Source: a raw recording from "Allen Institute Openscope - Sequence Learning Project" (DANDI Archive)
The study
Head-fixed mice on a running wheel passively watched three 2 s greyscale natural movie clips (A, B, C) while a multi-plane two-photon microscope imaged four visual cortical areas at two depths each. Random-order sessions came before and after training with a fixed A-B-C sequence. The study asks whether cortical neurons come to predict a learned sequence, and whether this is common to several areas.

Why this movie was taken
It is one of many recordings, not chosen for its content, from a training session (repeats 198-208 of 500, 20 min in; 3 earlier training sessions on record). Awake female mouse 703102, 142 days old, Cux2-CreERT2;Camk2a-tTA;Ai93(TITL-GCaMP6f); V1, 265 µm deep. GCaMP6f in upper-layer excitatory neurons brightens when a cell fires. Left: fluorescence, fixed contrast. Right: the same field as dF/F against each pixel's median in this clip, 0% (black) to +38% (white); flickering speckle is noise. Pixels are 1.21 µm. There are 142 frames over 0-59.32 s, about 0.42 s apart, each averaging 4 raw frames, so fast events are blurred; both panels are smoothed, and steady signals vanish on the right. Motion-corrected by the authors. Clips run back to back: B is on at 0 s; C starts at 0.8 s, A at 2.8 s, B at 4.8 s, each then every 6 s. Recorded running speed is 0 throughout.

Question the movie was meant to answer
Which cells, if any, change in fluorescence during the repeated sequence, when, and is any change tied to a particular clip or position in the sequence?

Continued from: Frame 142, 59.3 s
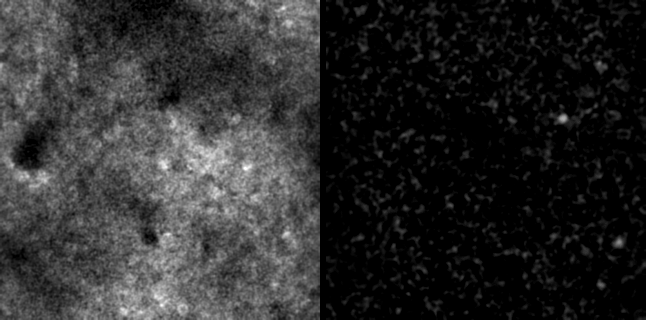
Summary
Excitatory neurons of mouse V1 fired in brief, staggered turns while most of the labelled population stayed quiet. GCaMP6f brightened with each burst and faded over one to several frames as calcium cleared. In this mouse line, population imaging detects only a minority of single spikes (PMC8060029), so quiet cells were not necessarily silent.

Many bursts came back at the same phase of the 6 s sequence. Of 150 active sources, about 29 repeated more than chance allows, whereas none of 120 quiet spots did, and almost none of the sources followed other periods. Repeats gathered late in C and early in A; the end of A was the quietest time. Strong bursts were often not repeats: the group at 5.9-6.3 s in B never returned in full, the late-B bursts at 24.4 and 36.2 s came from two neurons about 75 µm apart, and the large recruitment at 55-56 s brought in mostly new cells.

Diffuse tissue fluorescence fell through A in all ten cycles and rose in nearly every B, with less regular dips near the end of B. Field position and sharpness stayed stable, so focus shifts do not explain these changes.

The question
Yes: some cells change at a fixed point of the sequence, but none on every repeat. A lower-right soma fired late in C in seven of ten presentations (2.1, 8.0, 14.3, 20.2, 26.1, 50.1, 56.4 s). A soma beside the large vessel fired at the start of A in six of ten (2.9, 8.8, 15.1 weakly, 21.0, 26.9, 50.9 s), and a right-hand soma early in A in five. A right-edge soma fired in C in five (1.7, 25.7, 37.4, 43.3, 55.5 s). Two further somata, in the lower half and upper left, each fired late in C in four. Three left-half cells fired together just after C onset at 13.0 and 37.0 s. The right-hand B pair and both late-B somata returned too seldom to count as B responders. For single cells, fixed order confounds content with position, and sensor lag and 0.4 s exposures prevent any test of prediction. For the diffuse signal, another recording of this animal with shuffled clips shows a similar course within each clip (correlation 0.87), so it depends largely on the clip shown.

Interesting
1. The best late-C cell and the A-onset cell both missed the three cycles between about 32 and 45 s and both returned near 50 s. Other C cells fired their strongest repeats meanwhile, so overall excitability did not simply fall. A change of gaze, placing other receptive fields on the effective features, could explain it. In other work, V1 responses to repeated clips are episodes with precise timing but variable size (PMC8397750). Confidence in the cause is low. Gaze and pupil size across all 500 repeats would test it.

2. The tissue cycle is spatially uneven: it rose left of centre at 48.4 s, but more toward the lower right at 50.9 s, and its size grows with resting fluorescence. This fits activity in dendrites and axons better than uniform screen light; in other work V1 neuropil responds more reliably than somata (PMC5519560). I am confident of the cycle and moderately so of the source. Comparing it with clip luminance and a recording with the screen on but the laser off would test it.

3. Neighbouring somata sometimes brighten together (5.5, 40.8, 56.0, 58.1 s) but fade differently. They may share input yet differ in spike number. Confidence is low, because chance, touching processes and neuropil spillover could contribute. Neuropil-corrected correlations against distance, compared with shuffled trials, would test this; paired recordings could test shared input.

